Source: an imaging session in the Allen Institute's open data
# Inhibitory responses in visual cortex shift early in a session with new pictures, and show no step when the mouse quits

Twenty-seven minutes into this session, the mouse stopped working. It had reported 98 of 121 picture changes by licking for water. Of the remaining 183 it reported three. It kept running on its wheel, and the same pictures kept flashing.

One might expect that moment to divide the activity of the visual cortex in two. In 394 inhibitory neurons of the primary visual cortex, it left no detectable step in the response to pictures. The large changes had come earlier, while the mouse was performing well. The pictures were new that day, and nearly half of the cells ramped up in the gaps between them, a pattern usually associated with familiar pictures. This ramp grew from weak to almost full strength within a few minutes. Over some twenty minutes, responses to the pictures themselves shrank by about two fifths. A comparison of the working half with the idle half would have credited attention with a change that was almost complete before the animal gave up.

## The circuit and the experiment

The upper layers of cortex contain several families of inhibitory neuron. From other work, parvalbumin (PV) cells follow local excitation quickly and restrain the cell bodies of excitatory neurons. Somatostatin (SST) cells are recruited more slowly and inhibit dendrites. VIP cells, concentrated towards the surface, mainly inhibit SST cells and are inhibited by them in return. Layer 1 holds further types that receive input from distant brain areas.

In this five-month-old female mouse, inhibitory neurons of all families made the calcium indicator jGCaMP8s. The recording therefore shows them side by side but cannot name them, and every family assignment below is an inference. Eight planes, each 400 µm wide and from 32 to 296 µm deep, were imaged about 9.5 times a second. The focus drifted over the hour, so this account concerns the 394 of 597 cell bodies that stayed adequately in view. There was no sign of the same cell appearing in two planes. Activity is given as a percentage of each cell's average brightness over the surrounding minutes.

A natural picture flashed for a quarter of a second every three quarters of a second, with grey in between. It repeated several times and then changed to another of eight, and a prompt lick earned water. On 191 occasions a flash was omitted. Five minutes of plain grey preceded and followed the hour-long task. By the protocol, this was the trained mouse's first day with these eight pictures. It ran for 79% of the hour, averaging 41 cm/s before quitting and 37 cm/s afterwards.

## 1. Cells near the surface favour the gaps between pictures

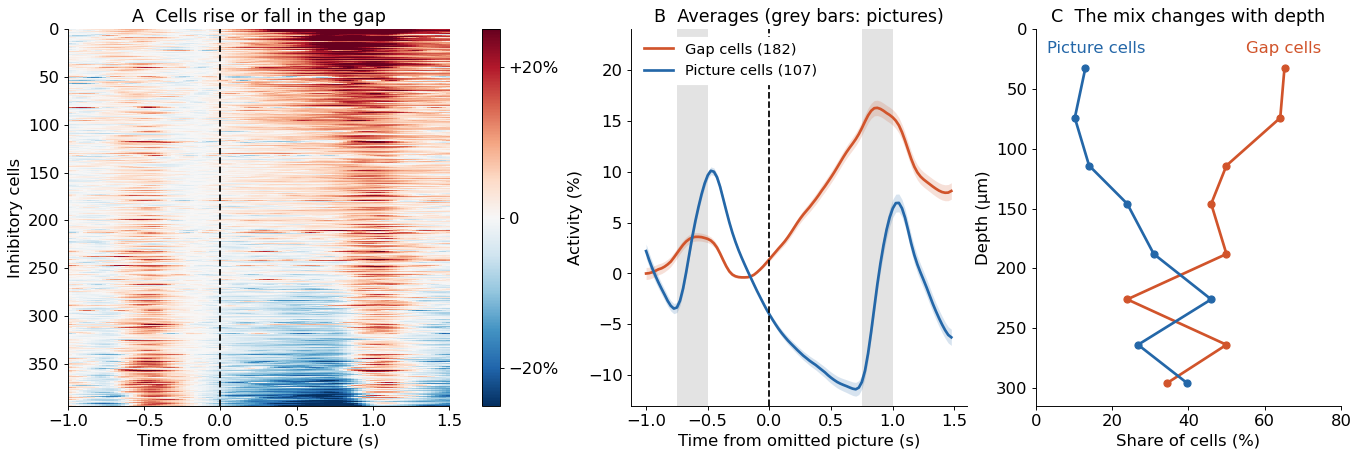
Most cells (84%) brightened at least slightly with the flashes, but an omitted flash pulled them apart. Activity climbed through the gap in 182 cells (46%), by 11% on average. It sank by a similar amount in 107 cells (27%). I will call these gap cells and picture cells. They are the two ends of a continuum, along which each cell kept its place: alternate omissions gave nearly the same values (correlation 0.96).

The mix depended on depth. In the two planes above 80 µm, in and around layer 1, gap cells outnumbered picture cells 40 to 7. Below 200 µm the two were about even, 73 to 68.

The climb looks like a signal that something expected is missing, but three observations favour a plainer reading. It began before the missing picture was due and passed that moment without a kink. After the last picture of the day, gap cells rose by 26% and were still 16% up three to five minutes later, long after any flash could have been expected. And the cells that ramped most were those that had been more active on the opening grey screen than during the first pictures (rank correlation 0.71). Both comparisons with grey hold during running.

Gap cells thus seem to prefer a blank screen. The probable mechanism is release from inhibition: each picture recruits other inhibitory cells that hold the gap cells down, and they recover when it goes. Their depth and their ramps suggest VIP cells together with layer 1 types. Picture cells are probably mostly PV and SST cells.

## 2. The ramp grows in within the first few minutes

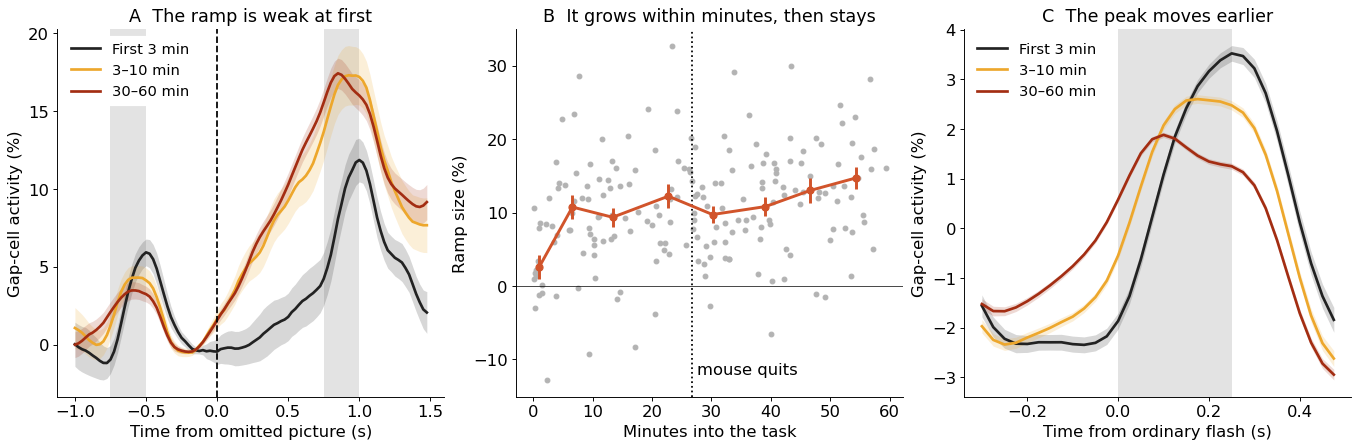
In the same task, Garrett and colleagues (2020, eLife) found that VIP cells were driven by novel pictures and showed little activity when one was omitted. With familiar pictures, VIP cells ramped up between flashes and through omissions. That was a comparison between sessions. Here the gap cells moved from something like the first pattern towards the second within one sitting, surprisingly fast given that the weak ramps in that study were averages over whole sessions.

During the first three minutes, 15 omissions raised their activity by only 2.6 ± 1.6% (mean and standard error). In minutes 3 to 10, the same cells rose by 10.7 ± 1.6%. The ramp then changed little, averaging 12.4% in the last half hour. No later run of 15 omissions averaged below 7%. By the three-minute mark, each picture had been flashed between 9 and 59 times.

Their timing on ordinary flashes changed too. At first, gap cells stayed flat until the picture appeared and peaked 250 ms later. By minutes 17 to 27 they were rising before the picture and peaked at 125 ms. In the last half hour they peaked at 100 ms. Their rhythm moved earlier in 82% of individual gap cells, by a median of 48 ms across the group. Picture cells peaked at about 275 ms throughout, so this was no slippage between the screen's clock and the microscope's.

The early deficit remained after allowing for running, acceleration, licking and picture identity. It also appeared in the cells with the steadiest focus. Its size is less certain than its direction. It rests on few omissions, the three-minute boundary was chosen by eye, and the ramp only doubles if the slope inside the gap is taken as the measure.

Nor were gap cells alone in shifting. The response to an omission moved upwards in four fifths of all cells, by 4.5 percentage points even in picture cells. The order of cells along the continuum was largely there from the start (correlation 0.79).

My guess is that new pictures leave behind a lingering suppression of the whole local network, which delays the recovery of gap cells and weakens after tens of exposures. However, the first minutes with new pictures were also the first minutes of the task. Only a session with familiar pictures could separate novelty from warming up.

## 3. Picture responses fade before the mouse quits

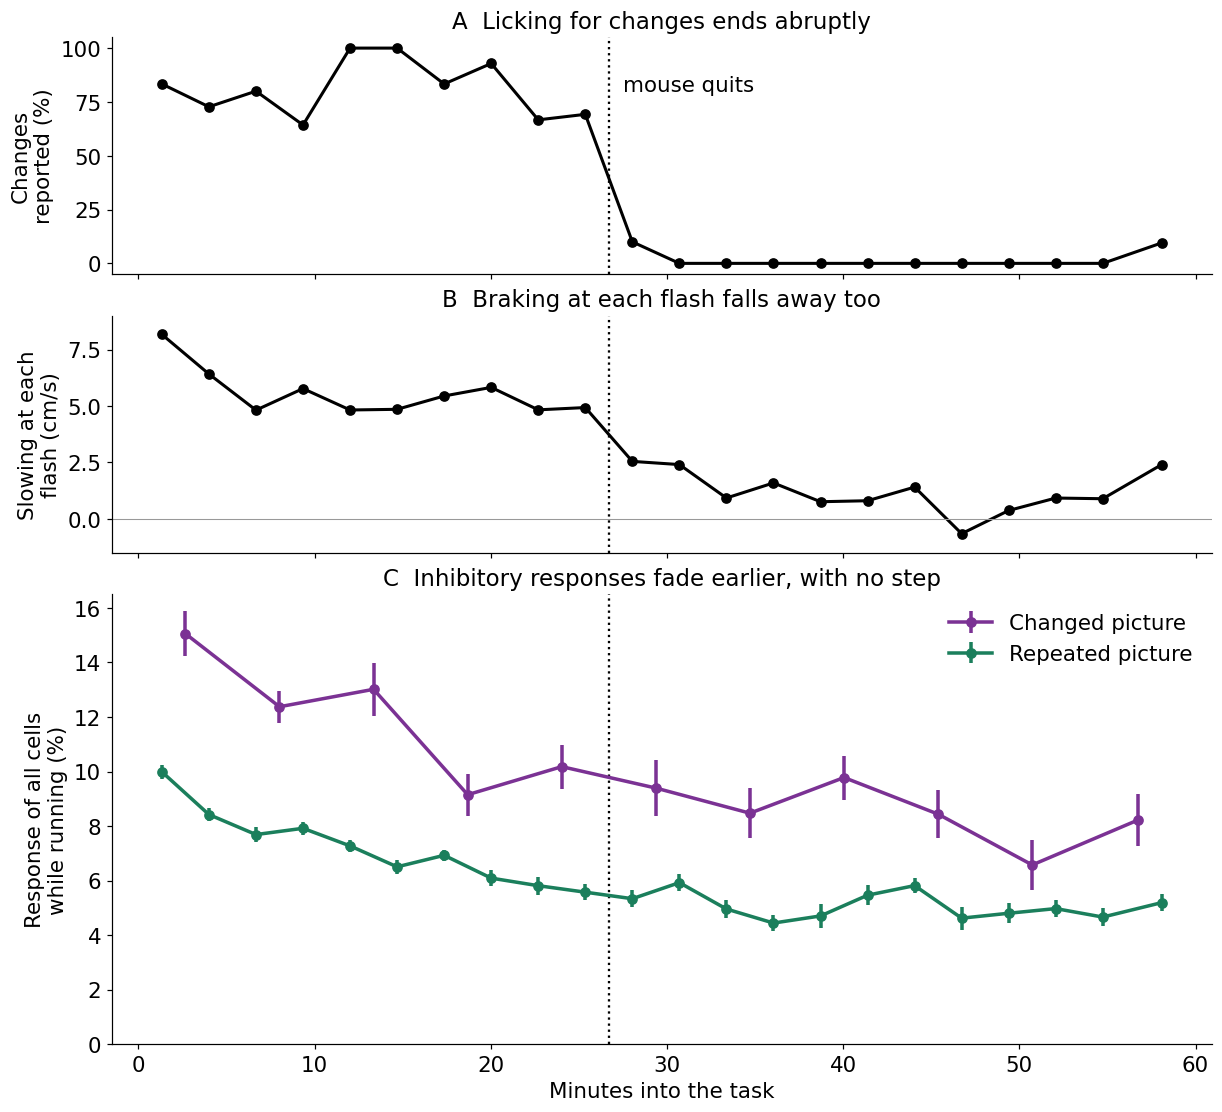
Quitting showed in the legs as well as the tongue. While working, the mouse braked by 5.6 cm/s at each repeated flash, as if preparing to stop and lick. In the last half hour it braked by only 1.1 cm/s.

The inhibitory population followed a different schedule. During running, its response to a repeated picture fell from 9.3% in the first five minutes to 5.1% in the last ten. That is a loss of 45%, with a time constant of about 14 minutes (95% interval 10 to 20). The response fell in 85% of cells and for all eight pictures. Gap cells lost 57% of theirs and picture cells about a third.

Of the total decline, 86% had happened before the mouse quit. The response was 5.6% in the five minutes before quitting and 5.8% in the five minutes after. Any sudden drop hidden in the trend was at most about a tenth of the response. The ramp of the gap cells also continued undiminished.

Running speed was similar in the early and late samples, at 51 and 55 cm/s. Drift may inflate the decline but does not explain it: against each cell's brightness over the whole session, the loss was still about a third. The 167 steadiest cells lost as much as the rest, and responses shrank both in cells that brightened over the hour and in cells that dimmed. Removing more of the glow from surrounding fibres made all flash responses smaller but left the loss at about two fifths. A failing indicator would have weakened the ramps too.

The response is the rise from the level just before a flash, so it also shrinks when activity between flashes grows, as it did in gap cells. In the steadiest cells, the peaks did not fall at all and the troughs rose towards them, although drift makes such slow changes in brightness hard to trust.

Two mechanisms could therefore contribute: habituation of the excitation that drives these cells, and a weakening of the suppression that follows each flash. Over days, PV cells are known to disengage from a familiar stimulus while SST cells become more active (Hayden and colleagues, 2021, Journal of Neuroscience). The decline here could be an early phase of the PV side of that shift. Slowly waning thirst or arousal remains a real alternative, since no pupil measurement was available. It is also possible that frequent running kept the cortex aroused and masked the effect of quitting.

## 4. The extra response to a change does not need the task

A changed picture evoked 1.64 times the response to a well-repeated one while the mouse worked (12.0% against 7.3%). In the last half hour, when it ignored nearly every change, the ratio was 1.68 (8.5% against 5.1%). The slow fading scaled both responses down together and preserved the contrast between them. The extra response lasted a single flash in the population as a whole.

Its size said little about the coming choice. In the first 220 ms, well before the typical lick at 560 ms, reported changes evoked 10.0% and missed changes 9.6%. Only 20 misses were available from the working period, so a modest difference could have escaped notice.

The picture that returned after an omission evoked almost as large a rise as a real change, 11.7%, although picture cells started from a lower level and peaked below their usual height. It also fooled the mouse, which licked at 41% of these returns and at only 7% of ordinary repeats. Yet the returns that drew licks had no larger responses than those that did not.

Adaptation that is specific to the repeated picture and recovers quickly could explain both enhancements. A different picture uses rested inputs, and a longer gap rests the same inputs, though it also lets leftover calcium clear. The inhibitory cells would then report fresh input automatically, and the decision to act on it would be made elsewhere.

## 5. Cells respond in a consistent order, and a few late ones build up over repeats

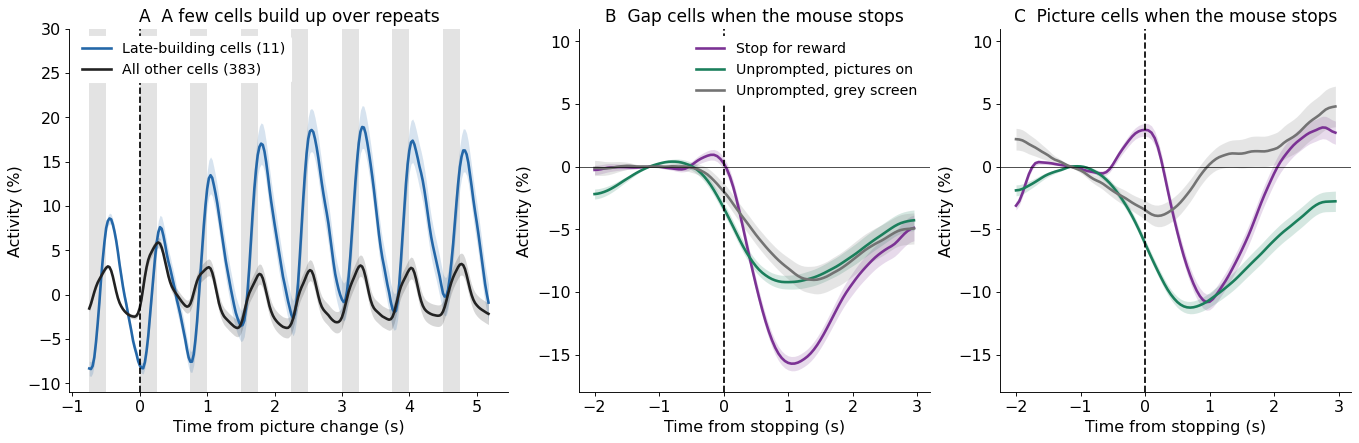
Among 214 cells with strong flash responses, the median cell reached half its peak about 110 ms after picture onset. The fastest tenth, mostly gap cells, did so by 50 ms and the slowest tenth took 170 ms or more. These calcium timings are uncertain by a few tens of milliseconds, but the order was a stable property of the cells, with a rank correlation of 0.79 between the working and idle halves.

The idle half also showed how cells adapt over repeats, free of rewards and licking. After allowing for running, 162 cells were less active on the fourth to sixth flashes of a picture than on the first. Eleven did the opposite (panel A). Randomly chosen starting flashes typically produced no cells of either kind.

These eleven showed little or no extra response to the change itself. Their peaks then climbed by about 11 percentage points, crested at the fourth or fifth flash, and subsided over the following several seconds. Their rise within each flash grew too, by about five points from the first to the second, so leftover calcium is not the whole explanation. All eleven changed in the same direction in the working half, which played no part in identifying them.

They were distinctive in other ways. All were picture cells. They were slow within each flash, reaching half their peak at 157 ms against 104 ms for other responsive cells. Their responses were about twice as large, and picture identity explained more of the variation in their activity, 31% against 13%. Relative to the size of their responses, however, they were no more sharply tuned.

Late and building responses would suit SST cells, whose excitatory synapses are known to strengthen with repeated use. But Heintz and colleagues (2022, Nature Communications) found that growth during a prolonged stimulus was the rule in PV and VIP cells and occurred in only a third of SST cells. Whatever their family, these few cells deliver their strongest activity two to three seconds after a change, when most of their neighbours have already adapted.

## 6. Most of the dip after a reward also occurs when the mouse simply stops

The mouse halted to drink, and about a second later 343 of the 394 cells had dimmed, while only five had brightened. The population fell by 13.5%. This could pass for a reward signal. But after quitting, the mouse ran in short sprints and made 258 similar halts without licking. These lowered activity by 10.0%, about three quarters as much, or half as much when the halt was brief.

Picture cells fell equally in both cases, by about 11% (panel C). Gap cells fell further with reward, 15% against 9% (panel B). An ignored picture change lowered gap cells by 2.5% on its own, leaving a few percentage points that might belong to licking or reward. The two kinds of halt came from different halves of the session, so that remainder is uncertain.

The final grey screen separated the groups more sharply. Across 40 halts there, gap cells still fell by 7.6%. Picture cells dipped by about 4% and on average were back within 0.5% of baseline a second later, although they had fallen by 11% during the last ten minutes of pictures. That average hides a split: 29 picture cells still fell, by 11%, while 22 rose by 14%. With pictures on, both sets fell. This dependence on the screen argues against movement of the brain as the cause.

Running therefore probably reaches gap cells by a route that needs no picture, such as cholinergic input. In picture cells its effect depends on what the mouse sees, but it is more than an amplifier of flash responses. It lifted their level between flashes by 12 percentage points and their rise at each flash by only two. Even on grey, they jumped briefly by 11% as each sprint began.

Pakan and colleagues (2016, eLife) also found that the effect of running on SST cells depends on visual context. On a grey screen, Dipoppa and colleagues (2018, Neuron) saw running excite most VIP cells, most SST cells and deeper PV cells, but suppress most superficial PV cells. A mixture of PV and SST cells could thus split as the picture cells did.

## 7. Preferences among pictures outlast the fading, with some drift

Responses differed reliably among the eight pictures in 312 cells (79%), including 96% of picture cells and 73% of gap cells. A typical selective cell's profile across pictures correlated at 0.69 between the working and idle halves. Profiles from two different cells correlated at only 0.11.

Stability was incomplete. Interleaved samples spanning the whole hour agreed better, at 0.82. The single favourite picture stayed the same between halves in 38% of selective cells, compared with 54% for interleaved samples and 14% by chance. Cells with the steadiest focus showed about the same drift, though optical change and the change in behaviour cannot be excluded.

The weaker late responses were no less informative. The population's response to one flash identified the picture 78% of the time in the working half and 77% in the idle half, where chance is 12.5%. A readout learned in the first half still scored 64% in the second.

What faded was the part of the response that all pictures shared. The spread of a cell's responses across pictures was about three percentage points both early and late. Inhibitory cells probably inherit their biases from fairly fixed sets of excitatory partners, while the fading acts mainly on some less selective influence.

## What the session suggests

In this one mouse, the inhibitory population changed on several time scales. It adapted to a repeated picture within one flash, developed its ramps within a few minutes, and lost about two fifths of its picture response over tens of minutes. From second to second it followed running closely. Whether the mouse was trying to earn water mattered surprisingly little to the picture responses measured here.

If the early changes do reflect familiarity, the fully novel state of this circuit lasts only a few minutes, and an average over a first day with new pictures mostly describes a circuit that has already begun to get used to them.

